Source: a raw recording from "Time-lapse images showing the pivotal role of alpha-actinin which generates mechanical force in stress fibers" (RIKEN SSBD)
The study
The authors compare mouse C2C12 myoblasts expressing an shRNA against all four isoforms of the actin crosslinker alpha-actinin with cells expressing a non-targeting shRNA. The recordings are confocal time-lapse of stress fibers, FRAP of GFP-actin on a stress fiber, and 4-hour migration movies on fibronectin-coated glass or soft gel.

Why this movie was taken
It is one of several control recordings in a single-cell migration assay, collected to compare control and knockdown cells on stiff and soft substrates. Live cells expressing the non-targeting shRNA were seeded sparsely on a 2.3 kPa fibronectin-coated polyacrylamide gel and grown overnight. Grey is phase contrast (37 °C, 5% CO2); there is no fluorescence, so stress fibers and alpha-actinin are not labelled. Single panel, 25 frames, 10 min apart, 0 to 240 min; 0.441 µm per pixel, field 353 x 265 µm. No stimulus or drug is recorded. One of 7 focal planes (2 µm apart) is shown throughout; contrast is fixed, bright halos can clip, and drift is not corrected. Stationary blurred rings or shading are probably optics or out-of-focus material, and whole-field brightness changes are probably instrumental (both inferred).

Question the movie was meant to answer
Do control cells on a soft gel change shape or position over 4 hours, and if so how, how far and in what direction?

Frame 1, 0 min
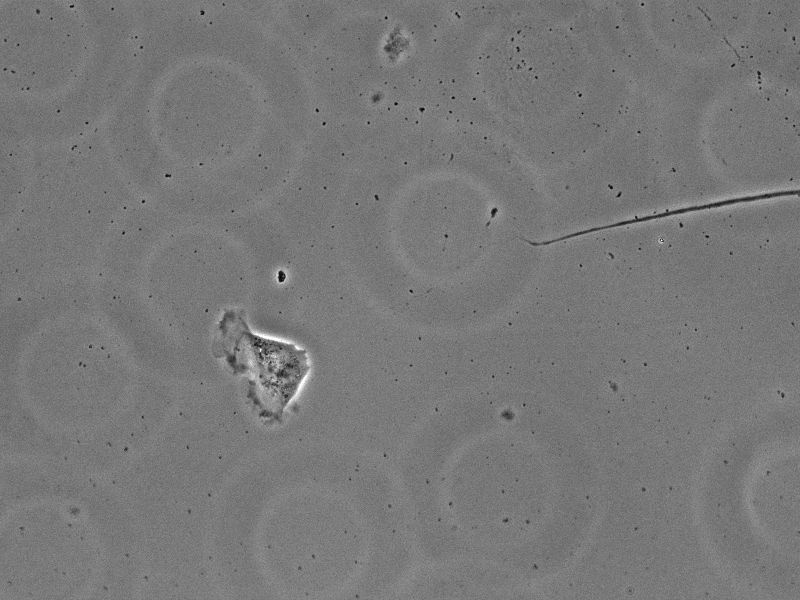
A lone C2C12 myoblast is adhering to fibronectin through integrins and probably pulling on a gel that is softer than the roughly 12 kPa often quoted for healthy mouse muscle fibres, although reported values vary widely (PMC9164127). In crawling cells generally, Arp2/3-driven actin assembly pushes out a thin lamellipodium, new adhesions grip the matrix, and myosin II contracts actin bundles to bring the body and rear forward. Alpha-actinin crosslinks those bundles and helps couple them to adhesions. This cell carries the non-targeting shRNA, so it should keep its alpha-actinin and gives the baseline for whether, and how directionally, such cells move on a compliant substrate.

The cell is already spread, about 45–50 µm across, and looks polarized. It extends thin, low-contrast lamellae on one side, split into two lobes whose dark, irregular margins are probably ruffles. The opposite side holds the thick, granule-rich body, bounded by smooth, straight edges with a strong phase halo, as expected of a steep margin under tension; the stress fibers themselves are not visible. I would guess that the lobed side is the front, with the two lobes perhaps competing, but one frame cannot show motion.

A slender process more than 100 µm long enters from the field edge and tapers to a fine tip. It is probably the extension or tail of a second, elongated myoblast whose body lies outside the field.

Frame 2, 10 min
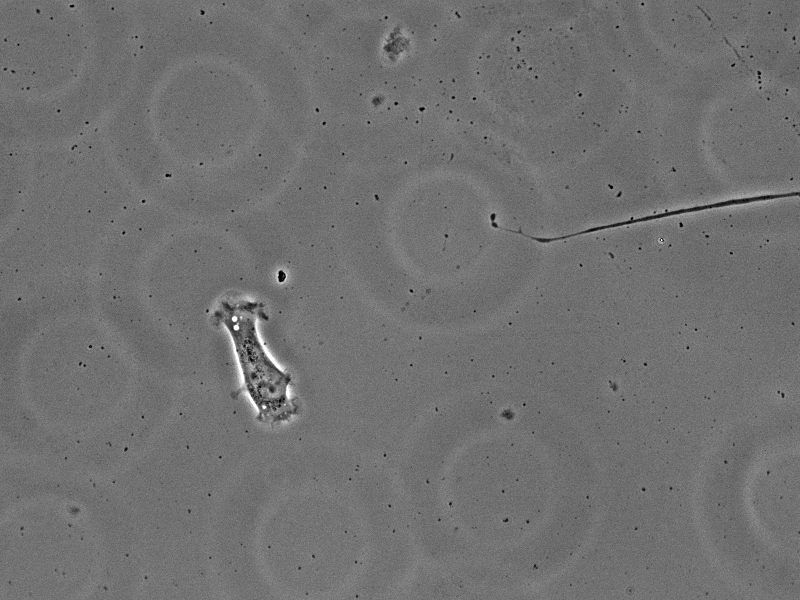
The myoblast has reorganized from a wedge into an elongated, bipolar cell whose two ends probably now pull against each other. The competing lobes of the first frame seem to have become opposite poles: each carries a ruffled lamella, while the thin sheet between them and the far corner of the body have drawn in. The ends stayed near their earlier positions, so this is mostly lateral retraction and reshaping rather than travel. My single-front guess therefore no longer fits.

The concave, haloed flanks suit cortical actomyosin spanning between adhesions concentrated at the ends, with side adhesions probably released; a small stub on one flank may be a leftover attachment. Round, phase-bright vacuoles have appeared near both ruffling ends, possibly macropinosomes closed from ruffles.

The other cell's process has drawn its bend back a few micrometres, and a fine thread now visibly links it to a particle, suggesting a tethered tail under tension.

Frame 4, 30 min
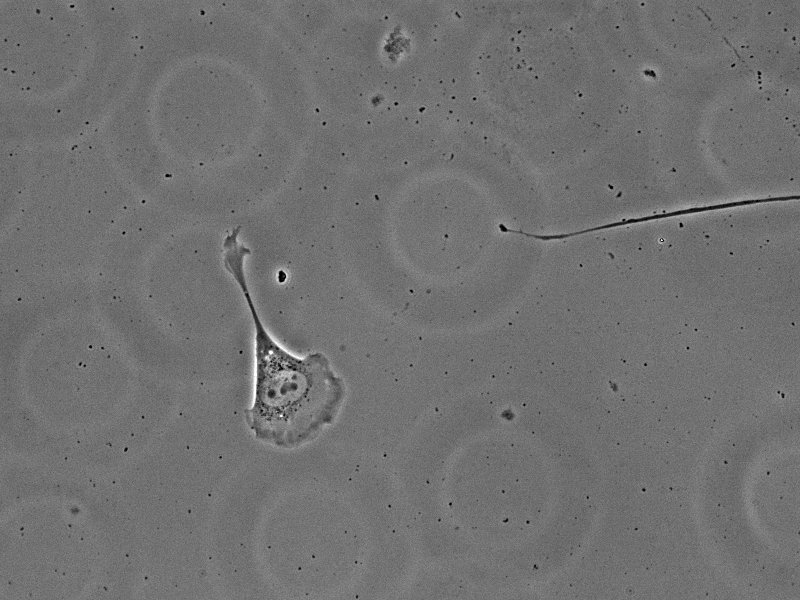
The myoblast is breaking the symmetry of its two poles: the nuclear end becomes a broad lamella, while the opposite end narrows into a stalk. Both ends first widened and ruffled; then the far pole collapsed sideways as its small fan advanced, about 30 µm in all. That pole is therefore still protruding, not simply a retracting tail. Side adhesions along the stalk probably let go while actomyosin drew in the flanks.

Around the nucleus, the sheet spreads 10–20 µm with a smoother, fan-shaped margin, suggesting sustained Arp2/3-driven assembly. The nucleus and its nucleoli stand out better, as expected if the body has flattened. The nucleus shifted only several micrometres toward the sheet, so the cell mostly stretched, to nearly 100 µm.

The bright vacuoles moved from the far pole toward the nucleus, supporting macropinosome trafficking.

The other cell's tip drew its particle inward several micrometres while the bend held, so that particle is cargo or a slipping attachment, not the fixed anchor I suggested.

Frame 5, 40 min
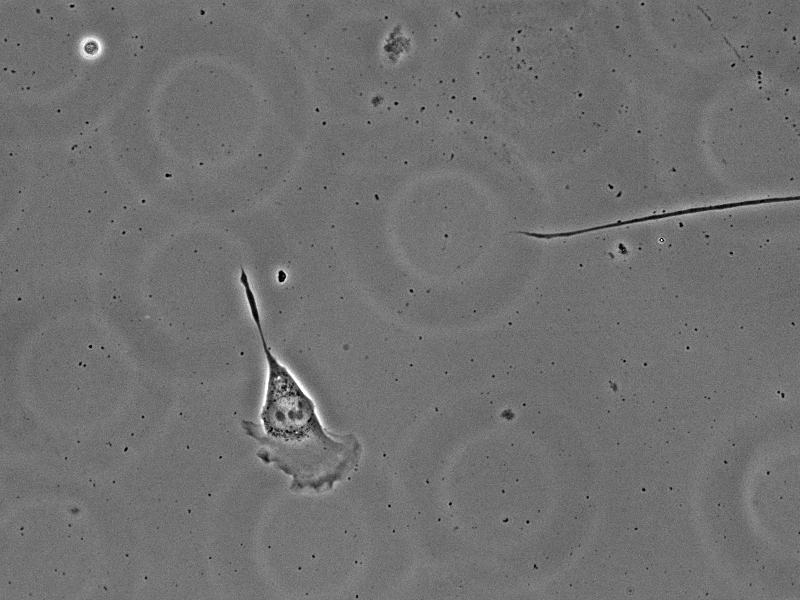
The myoblast now moves as a whole, with the nuclear end leading and the far pole becoming its tail. The front advances about 20 µm, the nucleus follows by about 11 µm, and the far tip withdraws by almost 20 µm, so length stays near 100 µm. Continued protrusion at the far pole, my earlier reading, did not last: its fan has collapsed into a dark, thickened spindle, suggesting adhesion release and actomyosin contraction with cytoplasm bunched in the stalk.

The lamella has also been redirected. Its sheet beside the nucleus drew in, leaving a straight, haloed flank, while a broad, ruffling sheet grew roughly opposite the tail. Granules stop near the nucleus's front edge, as expected if dense lamellar actin excludes organelles. A notch separates a small side lobe, probably an adhesion-held remnant of the earlier margin.

The neighbouring process has lost its tip particle and moved only a few micrometres, favouring a detachable attachment over a structural end.

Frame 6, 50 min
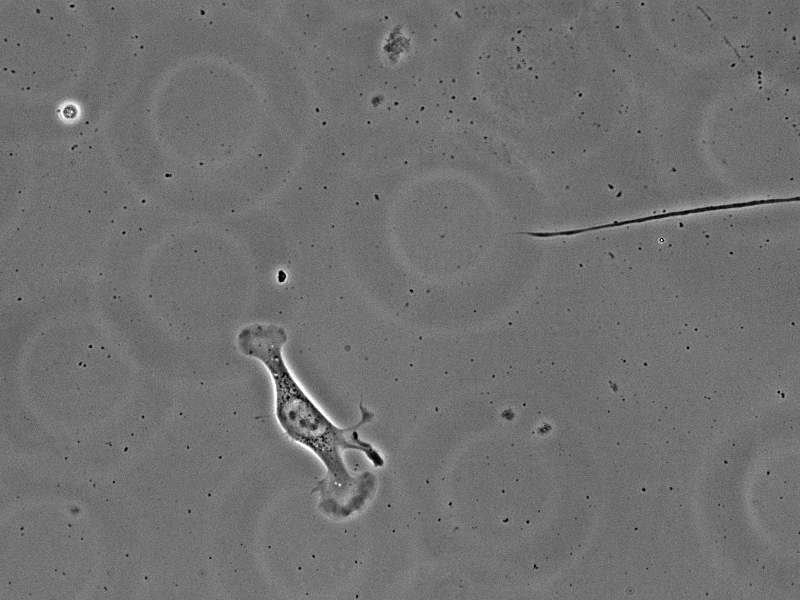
The myoblast loses its single-front polarity and becomes bipolar again, so the far pole was not the committed tail I described at 40 min. The dark spindle shortened by almost 30 µm, and its end is now a ruffled fan about 20 µm wide. Adhesion release and actomyosin recoil probably came first, then local Arp2/3-driven spreading with new adhesions, but 10-minute sampling hides the order.

The broad front has broken up. Its sheet withdrew from one side, leaving fine spikes that are probably retraction fibres, while a narrower fan reaches almost 20 µm beyond the old edge. Beside it, two side arms, one thin and branched and one with a thick, dark end, look like remnants of a collapsing lamella still held at adhesions. Small bright vesicles lie behind both fans, consistent with macropinocytosis at each.

The nucleus shifted only about 6 µm, so the ends remodelled far more than the body travelled. Concave, haloed flanks suggest the two poles again share tension. The neighbouring process withdrew only slightly.

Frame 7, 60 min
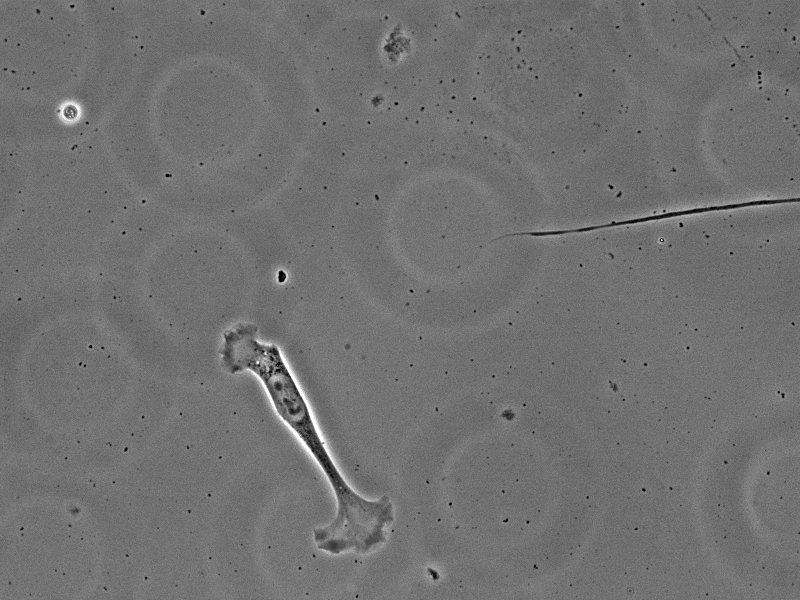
The myoblast keeps protruding at both ends, stretching into a dumbbell about 125 µm long, as if the two poles were in a tug-of-war. The fan ahead of the nucleus advances about 17 µm and widens to roughly 40 µm. The opposite fan turns sideways, moving about 9 µm with a more jagged margin, as expected of active ruffling. Both side arms have disappeared, probably through adhesion release and resorption, consistent with my reading of them as remnants.

The nucleus moves about 11 µm toward the smaller fan, away from the larger one, reversing its 40-min shift. Granules and bright vesicles collect beside it at that end, while a thin stalk forms behind. Protrusion size therefore does not predict body movement. The nucleus has also narrowed by about a third, probably squeezed by the tensed actomyosin flanks.

The neighbouring process now ends in a curved thread reaching about 15 µm farther, so it is not simply a withdrawing tail.

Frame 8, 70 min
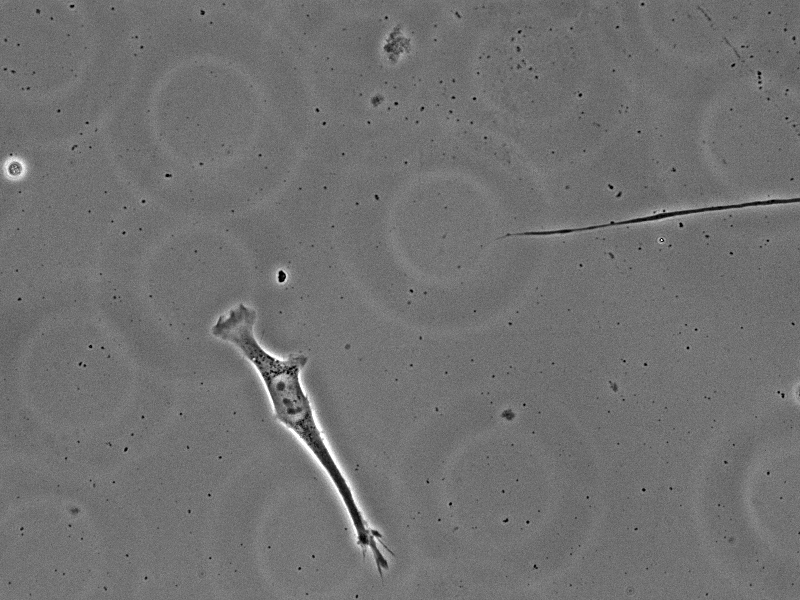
The myoblast loses its larger fan, so the tug-of-war tips toward the smaller one. The roughly 40 µm lamella collapses into a dark, thick stalk, its margins drawing in almost 20 µm on each side, as expected if adhesions released and actomyosin contracted. Fine spikes remain, some with dark tips that are probably residual adhesions. The longest reaches about 15 µm past the 60-min edge, so the fan may have advanced before collapsing, although these spikes could be new protrusions.

The opposite fan advances about 8–10 µm and turns, still with a ragged, ruffling margin. Granules enter the neck behind it, and a small ruffled lobe buds from the shoulder beside the nucleus, a possible third protrusion site. The nucleus barely moves but looks slightly broader, suggesting that squeezing has eased. The cell has therefore repolarized without yet travelling, and earlier reversals caution against calling this end the settled front.

The neighbouring process draws back only its terminal thread, by a few micrometres.

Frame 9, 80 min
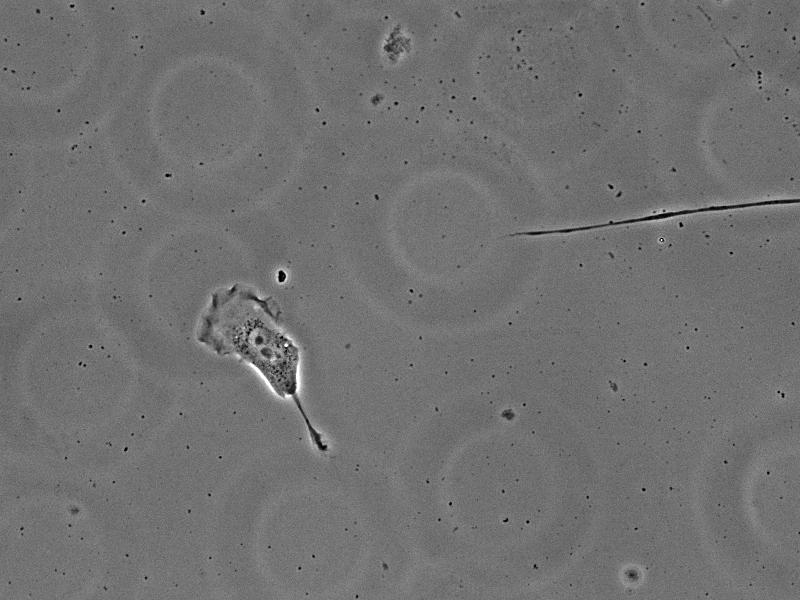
The myoblast wins its tug-of-war by letting go at the rear, converting polarity into whole-body travel. The old fan's end pulls in about 40 µm from its stalk (roughly 60 µm from the longest spike), leaving a thread about 30 µm long with a dark, bulbous tip. Adhesions there probably failed under actomyosin tension, and the stretched stalk recoiled. The nucleus follows by about 24 µm, its largest step so far, and looks rounder, as if squeezing has eased.

The front gains only about 10 µm but nearly doubles in width, to almost 40 µm, with a continuous ruffled rim. In fibroblasts, tail release triggers such spreading, perhaps by freeing membrane and actin; here 10-minute sampling cannot show which came first. The sheet fills the concave flank toward the shoulder lobe, which probably merged into this front rather than becoming a rival. Granules still stop behind the lamella. The neighbouring process barely changes.

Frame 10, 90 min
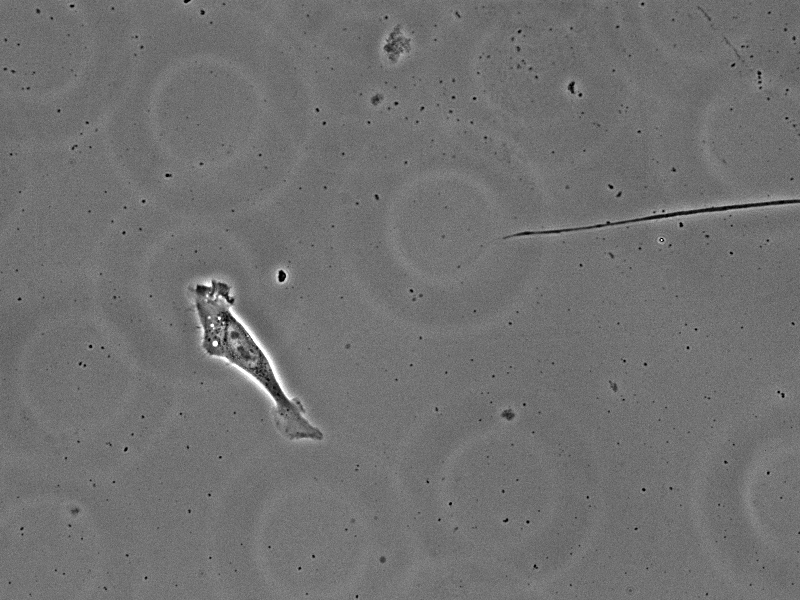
The myoblast reverses polarity again: its broad front collapses while its apparent tail reopens, so my 80-min claim that it had won the tug-of-war was premature. The front lamella shrinks from almost 40 to about 20 µm wide as one side draws in to a straight, haloed flank. Its leading edge barely advances, and its rim piles into dark, folded ruffles, as expected when protrusion continues without stable adhesion. Bright vacuoles up to about 2–3 µm wide appear behind the ruffles and beside the nucleus, probably macropinosomes.

The rear thread thickens into a granule-containing stalk ending in a thin fan almost 20 µm wide. Its tip withdraws about 6 µm, so that pole mainly spreads sideways. The thread probably kept enough adhesion to support renewed Arp2/3-driven protrusion.

The nucleus shifts about 10 µm, mostly sideways, and becomes slimmer, suggesting renewed squeezing between tensed flanks. End-to-end length stays near 85 µm. The neighbouring process barely changes.

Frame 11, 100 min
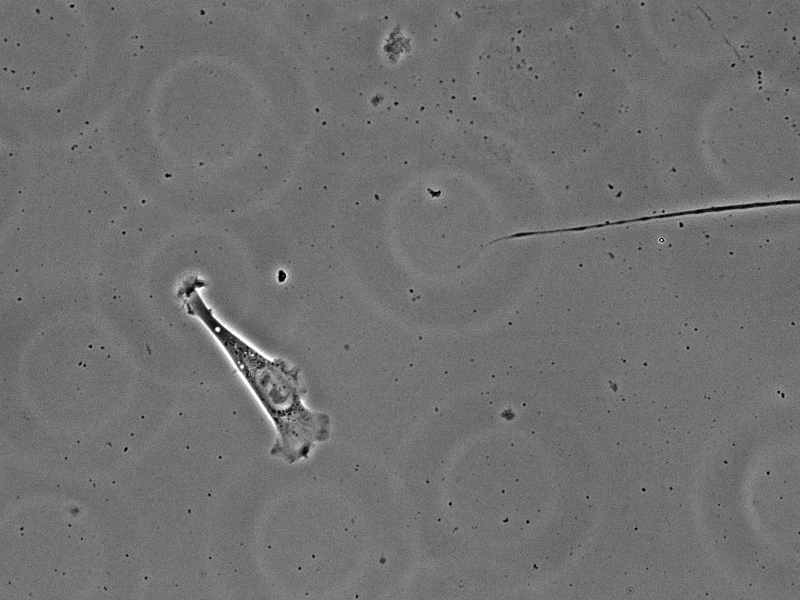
The myoblast completes the reversal begun at 90 min: the reopened tail becomes the dominant front, and the nucleus moves about 25 µm toward it, roughly undoing its 80-min step. The new fan widens to about 30 µm and its edge advances about 10 µm. A ruffled margin also opens beside the nucleus, consistent with Arp2/3-driven spreading along this flank.

The former front collapses into a dark stalk about 10 µm wide, capped by folded ruffles. Its tip does not withdraw but shifts about 10 µm sideways, so the cell lengthens to about 95 µm. Side adhesions there probably failed while the tip kept its grip, leaving a tail under tension between straight, haloed flanks. Bright vacuoles now trail in the stalk as the nucleus moves past them. The nucleus is broader and its nucleoli clearer, suggesting that squeezing eased as the body spread.

The neighbouring process shows a curved thread reaching about 10 µm farther, probably renewed probing.

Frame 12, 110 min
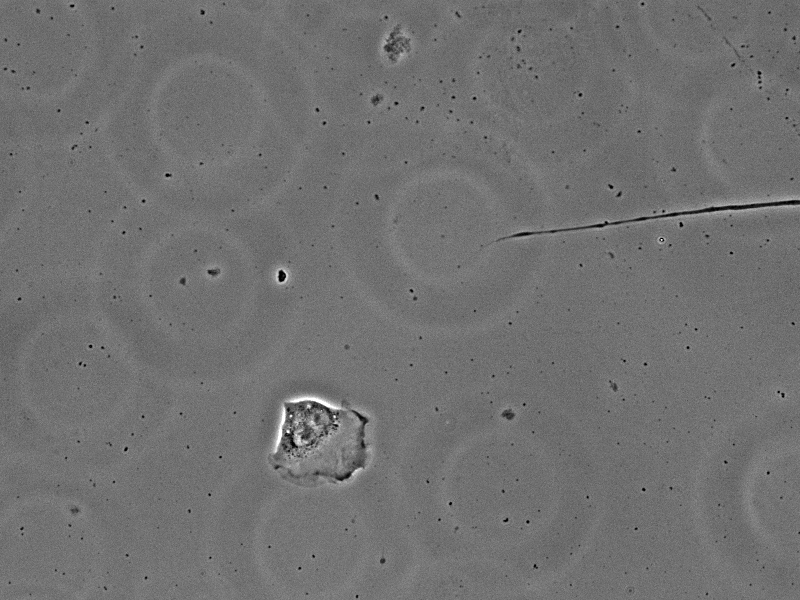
The myoblast frees its tail and becomes a compact cell with a single front, supporting the 100-min reading of a tail under tension. The rear edge lies about 70 µm from the old tip, and cell length falls from about 95 to 50 µm. Tip adhesions or the stalk probably failed, and actomyosin and membrane tension drew the stalk into the body. Unlike at 80 min, no connecting thread is visible. A small dark fragment lies within a few micrometres of the old tip, possibly torn-off cytoplasm left on the matrix. A larger, haloed one about 13 µm beyond it is probably only debris, because a similar object was drifting toward this place across the field at 90 and 100 min.

The nucleus moves a little over 20 µm forward, while the fan spreads roughly 10–20 µm and merges with the flank ruffle into one broad lamella on two sides. Released membrane and actin may feed this spreading, but the order is unresolved. Granules and vacuoles stay around the nucleus, leaving the sheet organelle-poor. Its dark, folded rim shows ruffling, so the front may not yet be stable.

The neighbouring process keeps most of its terminal thread, shortening by only a few micrometres.

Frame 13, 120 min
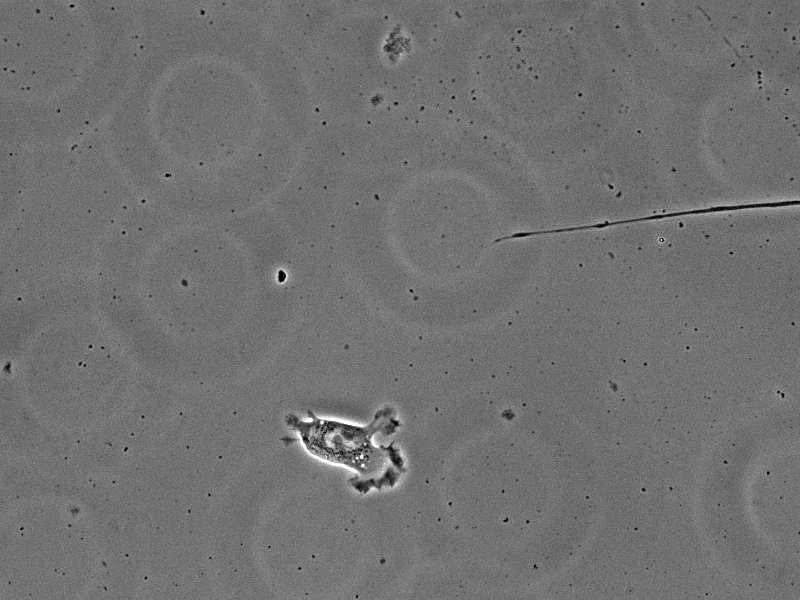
The myoblast keeps travelling toward its new front, but the single broad lamella breaks into two. The nucleus moves about 13–15 µm the same general way as before, and the leading edge gains roughly 15 µm on one side. The sheet beneath the nucleus meanwhile draws in to a straight, haloed flank, as expected if side adhesions released under actomyosin tension.

A ruffled lobe on a short neck now sits beside a larger, crescent-shaped front, with a concave gap between them. Protrusion probably continued at both sites while the margin between them collapsed. Their dark, jagged rims suggest ruffles folding back on poorly anchored lamellae, and bright vacuoles behind the crescent again fit macropinocytosis.

Two small, spiky projections at the rear lie near the former margin. They are probably adhesion-held remnants, although renewed protrusion is possible.

Of the two objects near the old tail tip, the larger has gone and a similar one now lies at the field edge along its earlier path, so it was drifting debris. The smaller has barely moved, as expected of a stuck remnant of the tail. The neighbouring process barely changes.

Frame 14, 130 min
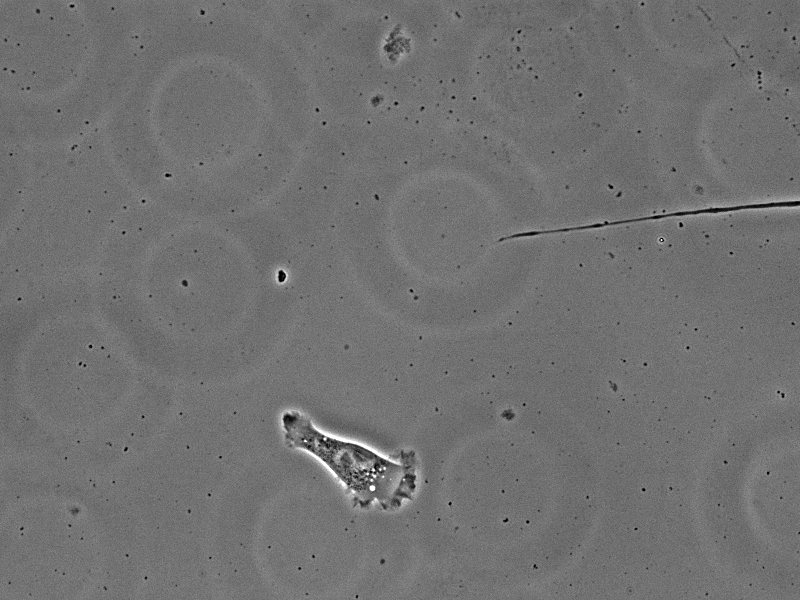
The myoblast resolves its split front into one, yet its rear also re-engages, so the cell stretches into a wedge rather than simply crawling forward. The side lobe's upper end draws in by almost 20 µm and the gap beside the crescent disappears, leaving a continuous ruffled lamella about 35 µm wide. The lobe probably lost adhesion and was pulled into the crescent, whose outer edge advances only about 5–8 µm.

At the rear, the two spiky projections give way to a lobe about 15 µm wide with a dark, ruffled end. This favours renewed Arp2/3-driven protrusion there over the passive remnants I suggested at 120 min. The nucleus moves about 9 µm toward the front while the rear holds, so length rises from nearly 60 to about 65–70 µm and the flanks become concave, as expected under tension.

Bright vacuoles between nucleus and front become more numerous, the largest about 3 µm, consistent with continuing macropinocytosis and perhaps fusion. The neighbouring process barely changes.

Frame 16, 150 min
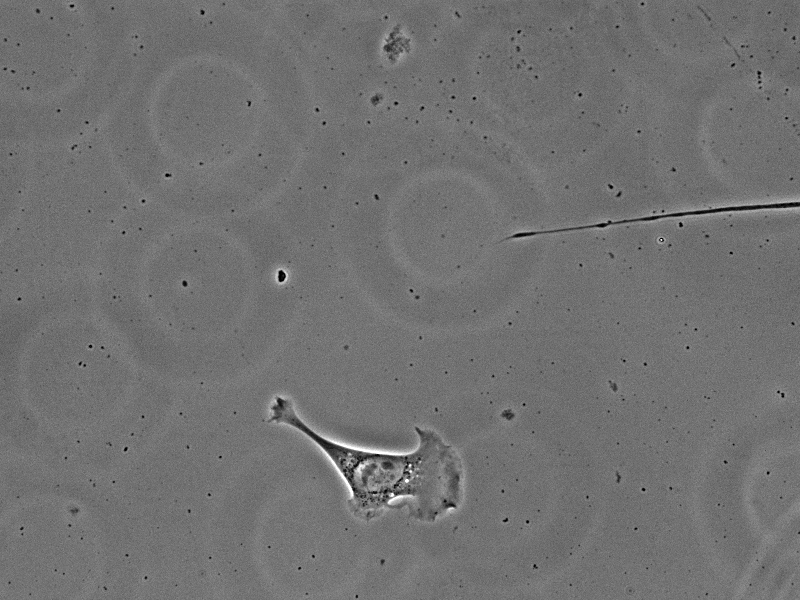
The myoblast commits more of its protrusion to one front, but its tail still holds, so the cell stretches from about 65 to 90 µm. The leading edge advances about 20 µm at a fairly steady pace, and the nucleus follows by about 12 µm, mostly in the second half. The lamella widens to roughly 40 µm. Its jagged, dark rim persists to 140 min, then becomes smoother with a dark band behind it, suggesting better-anchored Arp2/3-driven spreading, with remaining ruffles folding rearward.

The front is not fully unified, correcting my 130-min reading: by 140 min a concave gap isolates a side lobe beneath the nucleus, which then flattens into a thin fan.

The rear narrows to a thin stalk as granules clear toward the nucleus. Its small spiky tip moves several micrometres outward, indicating continued grip and some protrusion. Concave, haloed flanks suggest tension between the ends. The largest vacuoles have shrunk or disappeared, consistent with macropinosome maturation, though focus could contribute. The neighbouring process changes little.

